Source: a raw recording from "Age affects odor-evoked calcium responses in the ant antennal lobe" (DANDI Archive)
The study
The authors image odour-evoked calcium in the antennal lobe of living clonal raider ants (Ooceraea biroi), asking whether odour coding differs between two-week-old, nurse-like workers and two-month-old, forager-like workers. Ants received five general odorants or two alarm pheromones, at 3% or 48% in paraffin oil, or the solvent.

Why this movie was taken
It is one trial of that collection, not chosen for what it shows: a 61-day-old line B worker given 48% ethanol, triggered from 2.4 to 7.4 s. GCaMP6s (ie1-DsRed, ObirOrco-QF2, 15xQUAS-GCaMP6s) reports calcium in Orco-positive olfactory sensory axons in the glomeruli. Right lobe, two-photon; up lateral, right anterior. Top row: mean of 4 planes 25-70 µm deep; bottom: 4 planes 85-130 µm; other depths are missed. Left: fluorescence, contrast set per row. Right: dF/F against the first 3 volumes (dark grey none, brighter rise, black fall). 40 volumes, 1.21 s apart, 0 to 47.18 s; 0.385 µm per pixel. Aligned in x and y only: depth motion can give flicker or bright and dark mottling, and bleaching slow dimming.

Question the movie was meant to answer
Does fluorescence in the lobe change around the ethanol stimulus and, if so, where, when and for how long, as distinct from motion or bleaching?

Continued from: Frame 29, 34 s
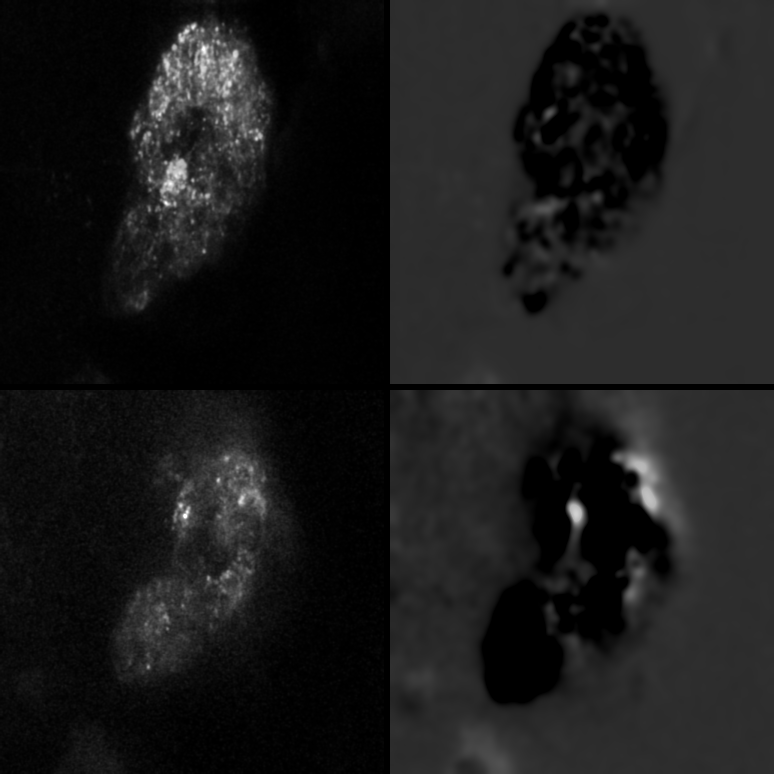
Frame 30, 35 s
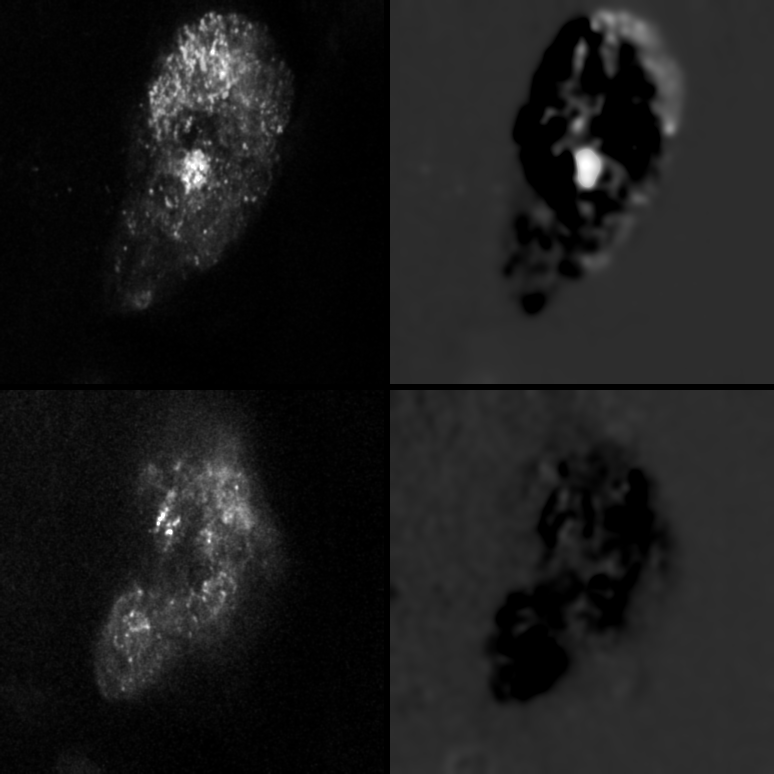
The third lurch is already over at depth while it is caught in the shallower planes, so the brain is still moving and no Orco-axon response is evident. The deep neuropil swings back posteriorly and medially to its resting position, and its bright anterolateral rim and compact spot disappear from dF/F although the small bright structure stays bright in raw fluorescence. In the shallower planes the lateral part and the posteromedial cluster are now displaced 6-9 µm anteriorly and slightly laterally, while the medial tip is at rest and the medial half shows both positions overlaid. Planes within the shallow group were therefore probably caught at different stages of the movement. The bright dF/F spot is the displaced posteromedial cluster, and the anterolateral rim is labelled axons over formerly dim space.

This mismatch resembles that at 19 s. If shallow planes are scanned before deep ones, a single jerk lasting about a second could be caught first at depth and then in the next shallow pass; real bending remains possible.

Deep darkening persists despite visible axons, so a depth offset is likelier than inhibition. The deep posterolateral cluster remains absent, but its calcium cannot be judged.

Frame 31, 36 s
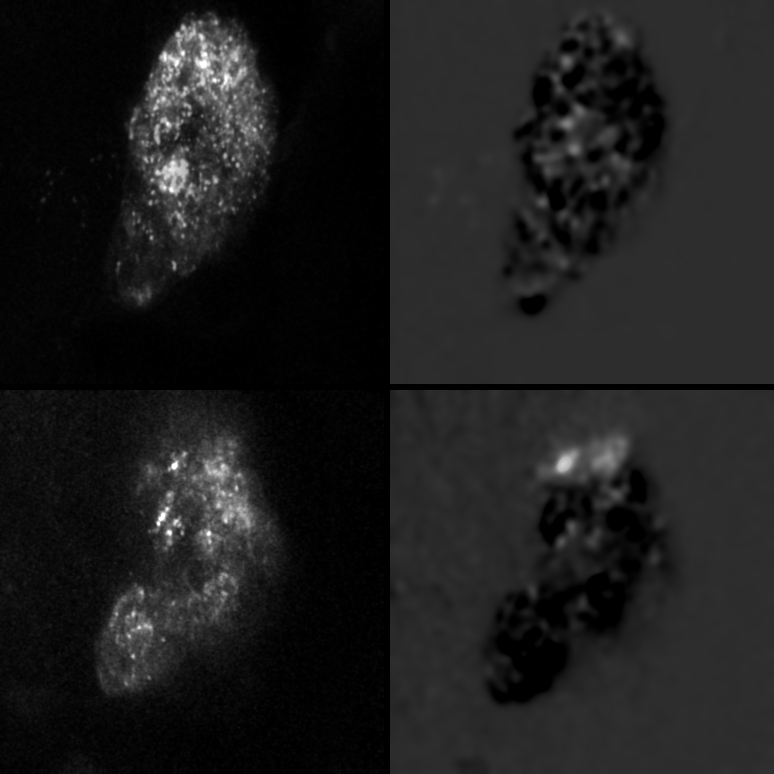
The brain settles after the third lurch, and the deep posterolateral brightening returns with it, so depth position explains that signal better than an olfactory response. The shallow lobe swings back posteriorly and slightly medially. Its anterolateral rim and the posteromedial cluster's apparent rise vanish from dF/F, although that cluster remains bright in raw fluorescence. They were displacement.

At depth, the neuropil hardly shifts sideways, yet the posterolateral cluster and the broader patch just anterior to it reappear together within one volume, close to where they sat before the lurch. Almost 29 s after the trigger closed, their joint return, the third for the cluster after a lurch, suggests the same labelled axons re-entering the sampled planes. Movement-linked calcium entry cannot be excluded.

The deep medial-posterior lobe and shallow medial tip stay dark while their axons remain visible, consistent with a residual depth offset plus some bleaching. The early shallow posterolateral response does not clearly return.

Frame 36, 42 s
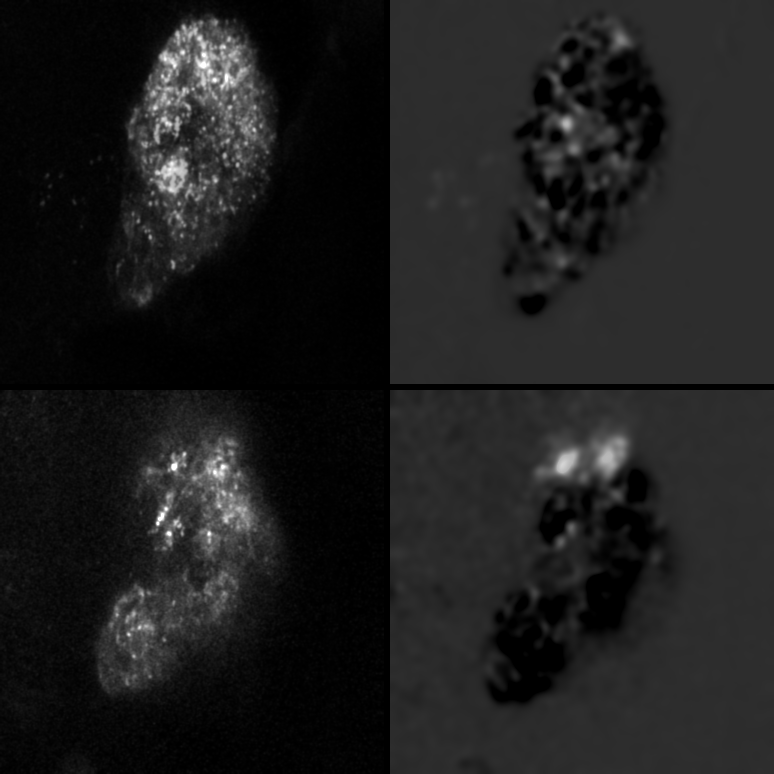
The ant's brain stays nearly still in plane, but its deep tissue probably makes a small excursion in depth, so the late posterolateral brightening again looks like movement rather than ethanol-driven calcium. The deep cluster and the patch anterior to it dim together at 39-40 s, then rebound together within one volume at 41 s and stay bright at 42 s, about 34 s after the trigger closed. The anterior patch now nearly matches the cluster.

The deep band between the lateral group and the medial-posterior lobe also darkens less at 40 s and more by 41-42 s. Rises and falls that relax toward baseline together fit tissue briefly nearing its original depth. Puncta at the lateral edge also sharpen when the patches return. Spontaneous or movement-linked calcium entry into both sets of axons remains possible.

The shallow lobe keeps its mottling and dark medial tip, with no clear return of the early posterolateral response.

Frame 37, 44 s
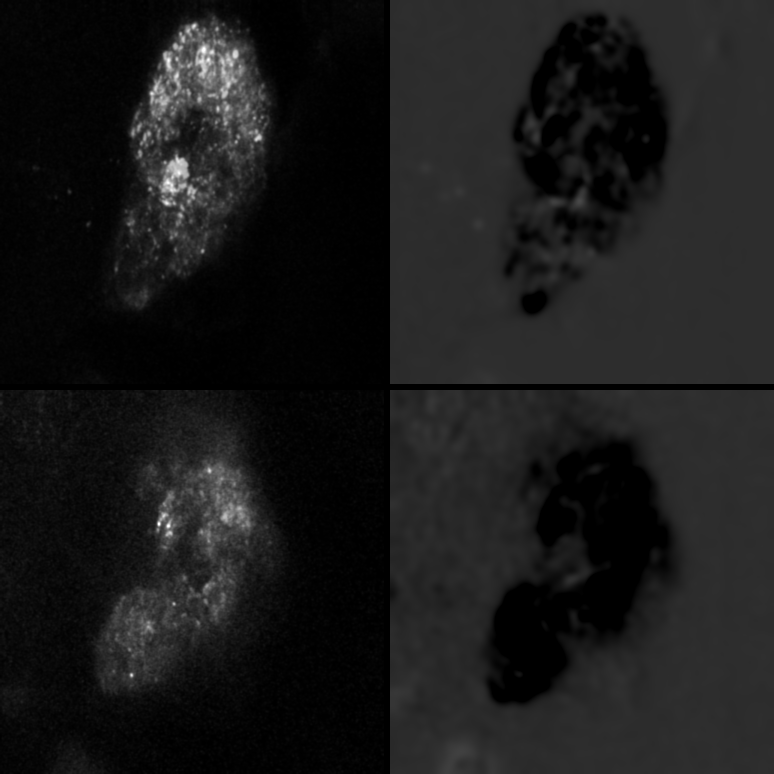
The ant's brain moves abruptly again, mainly in depth, so this near lobe-wide darkening is not convincing evidence that Orco-positive axons have fallen silent. Within one volume, almost all the deep neuropil and most of the lateral part of the shallow lobe fall below baseline, while outlines barely shift sideways.

The tissue's texture is redrawn. The deep medial-posterior lobe loses its internal outlines and looks smoother, the shallow dim core widens, and the sparse puncta posterior to the lobe give way to a different set. The unidentified medial structure also reappears, clearest at depth, as in earlier lurches. Both deep lateral-edge patches vanish together along with their bright puncta, again faster than GCaMP6s usually decays and more like axons leaving the sampled planes.

This closely resembles 23 s, when a depth shift preceded a swing. Coming about 10 s after the third lurch, it is probably a fourth spontaneous movement, though some real calcium decrease could be hidden.

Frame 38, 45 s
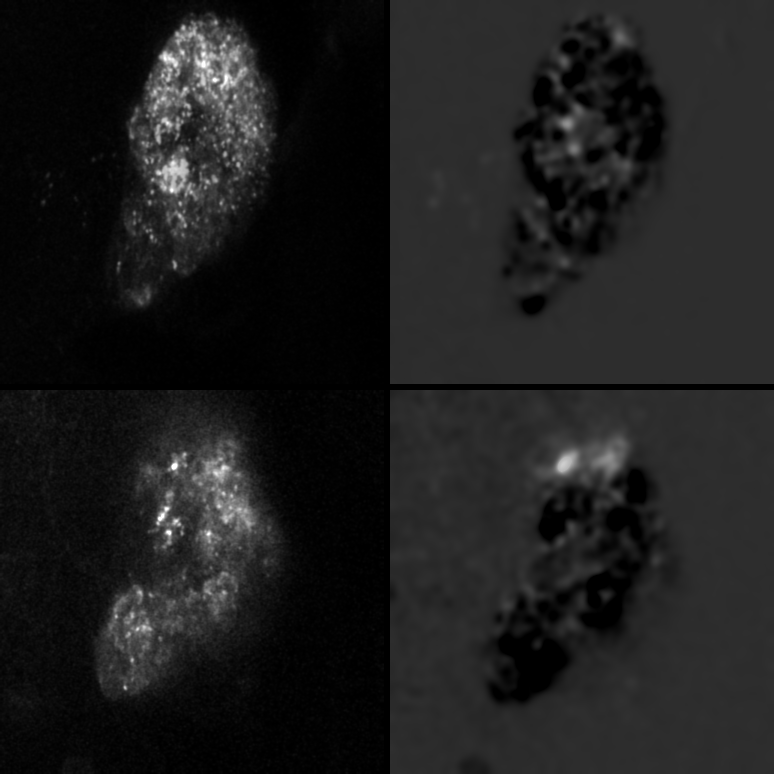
The brain largely resettles in depth, and the two deep lateral-edge patches return with it, so the darkening at 44 s was mostly reversible movement rather than Orco-positive axons falling silent. Within one volume the posterolateral cluster and the broader patch anterior to it brighten together near their earlier sites, and bright puncta reappear in raw fluorescence. About 37 s after the trigger closed, this fourth return of the cluster after a movement again favours axons re-entering the sampled planes, although movement-linked calcium entry remains possible.

The deep medial-posterior lobe regains its internal outlines, and a ring-like glomerular outline reappears anterior to it. The shallow dim core narrows, bringing a faint dF/F rise at its margin, and the medial structure largely leaves the planes. Unlike after 23 s, no anterolateral swing is captured, though a brief one could fall between samples.

Persistent dark patches over visible axons indicate a residual depth offset, perhaps with bleaching. The early shallow posterolateral response does not clearly return.

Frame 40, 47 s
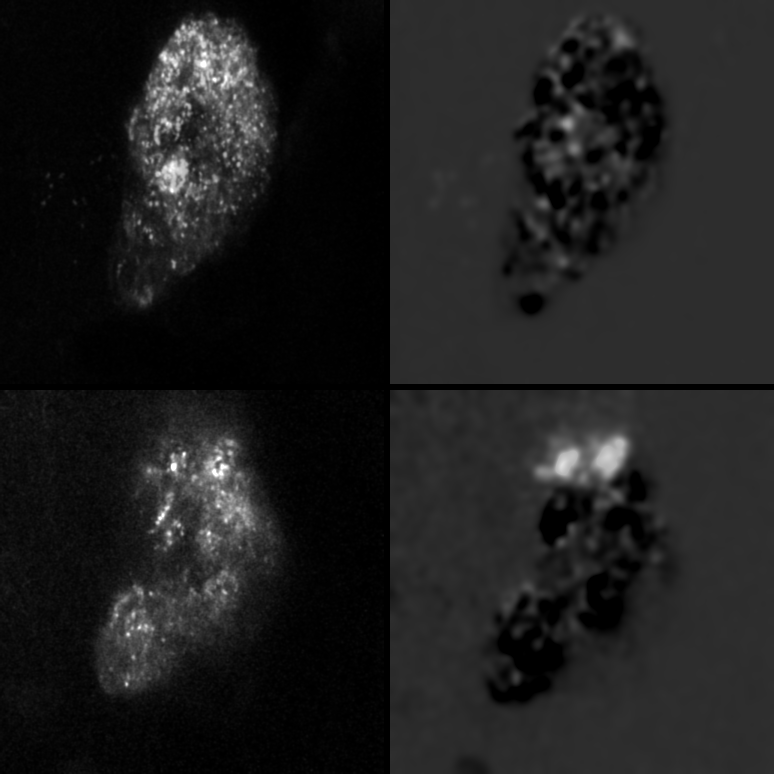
The brain keeps creeping in depth after the fourth movement, so the late lateral-edge brightening is still better explained by axons entering the sampled planes than by ethanol-driven calcium. From 45 to 47 s the anterior patch climbs steadily, from clearly fainter than the posterolateral cluster to slightly larger and nearly as bright, while the cluster broadens and gains a small posterior extension. Outlines barely shift sideways, but raw fluorescence resolves both into tight groups of bright puncta, probably two glomeruli coming into the planes, and dark areas in the medial-posterior lobe break up slightly. A smooth rise over about two seconds also suits GCaMP6s, so spontaneous or movement-linked calcium entry remains possible.

The shallow lobe holds its mottling and dark medial tip. The fibres posterolateral to the lobe stay near or below baseline, as they have since about 17 s. Overall, the best candidate ethanol response in the lobe is the shallow posterolateral patch from about 5 to 16 s, with two fainter neighbours; it is modest, and one trial cannot confirm it. The fibres outside the lobe follow stimulus delivery over much the same seconds. Widespread darkening probably combines lasting depth offset with some bleaching.

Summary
Antennal sensory neurons send axons into glomeruli of the antennal lobe. Odorant-opened Or/Orco channels drive spikes, calcium enters the terminals, and GCaMP6s brightens. Within the lobe, the driver targets this Orco-positive input. At 0 s the terminals are at rest, with one compact posteromedial cluster already bright. From about 5 s, some 2-3 s after the trigger, a glomerulus-sized patch of shallow posterolateral axons brightens by up to about 35%, joined by two fainter neighbours. It persists beyond the trigger's end and fades by 16-17 s, as calcium clearance and slow sensor decay would predict. Fine labelled fibres outside the lobe, posterolateral to it, rise abruptly at 5 s, peak at 8-10 s and decay over the same seconds. A deep posterolateral cluster rises at 7-8 s but then flickers.

From 18 s the brain itself moves. Lurches at 18-19, 24 and 34-35 s carry the lobe up to about 10 µm anterolaterally and mostly reverse within one or two volumes; depth shifts at 23 and 44 s darken it widely. The deep cluster and a patch anterior to it repeatedly return as the tissue resettles, and both are bright at 47 s. Darkening over still-visible axons suggests a lasting depth offset, plus some bleaching.

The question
The movie answers it partly. Fluorescence probably rises with ethanol in one shallow posterolateral patch and its neighbours, from about 5 to 16 s, clearest at 6-11 s. It is modest: a second ethanol trial of this ant, at a slightly different depth, shows at most a rise of about 10% in the corresponding place. The fibres outside the lobe rise from 5 to about 15 s and brighten in the same volume in that trial and in an isopropanol trial, so they follow stimulus delivery, not ethanol specifically. A deep posterolateral rise at 7-8 s has suitable timing and recurs in both other trials, but its loss and return at 12-17 s and after later movements keep it ambiguous. No broad recruitment appears, and the bright posteromedial cluster shows no rise.

The large changes at 18-19, 23-24, 34-35 and 44 s are movement: outlines or textures change with dF/F. The late deep pair at 36 and 47 s is more likely depth offset than a response. Slow bleaching cannot be separated from that offset, and weak or unsampled responses could be missed.

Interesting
1. Fibres outside the glomeruli give the cleanest stimulus-locked signal. They do not flicker with the neuropil and never return with later movements, so I am fairly confident of calcium entry. Which cells they are, and whether odour or airflow drives them, is unknown. Tracing them and giving solvent and clean-air trials would test this.

2. The brain moves repeatedly, with episodes beginning near 18, 23, 34 and 44 s. Muscle contractions or haemolymph pressure pulses could drive it. The second ethanol trial has no such lurch and the isopropanol trial lurches only after about 30 s, so a direct ethanol effect is unlikely. Filming antennae, mouthparts and abdomen would test the cause.

3. Two deep lateral-edge groups brighten together late, from about 20 s after the trigger closes. Re-entry into the sampled planes is likeliest, but delayed, spontaneous or movement-linked calcium entry is possible. Denser, faster volumes aligned in depth, with a calcium-insensitive marker in the same axons, would separate these.

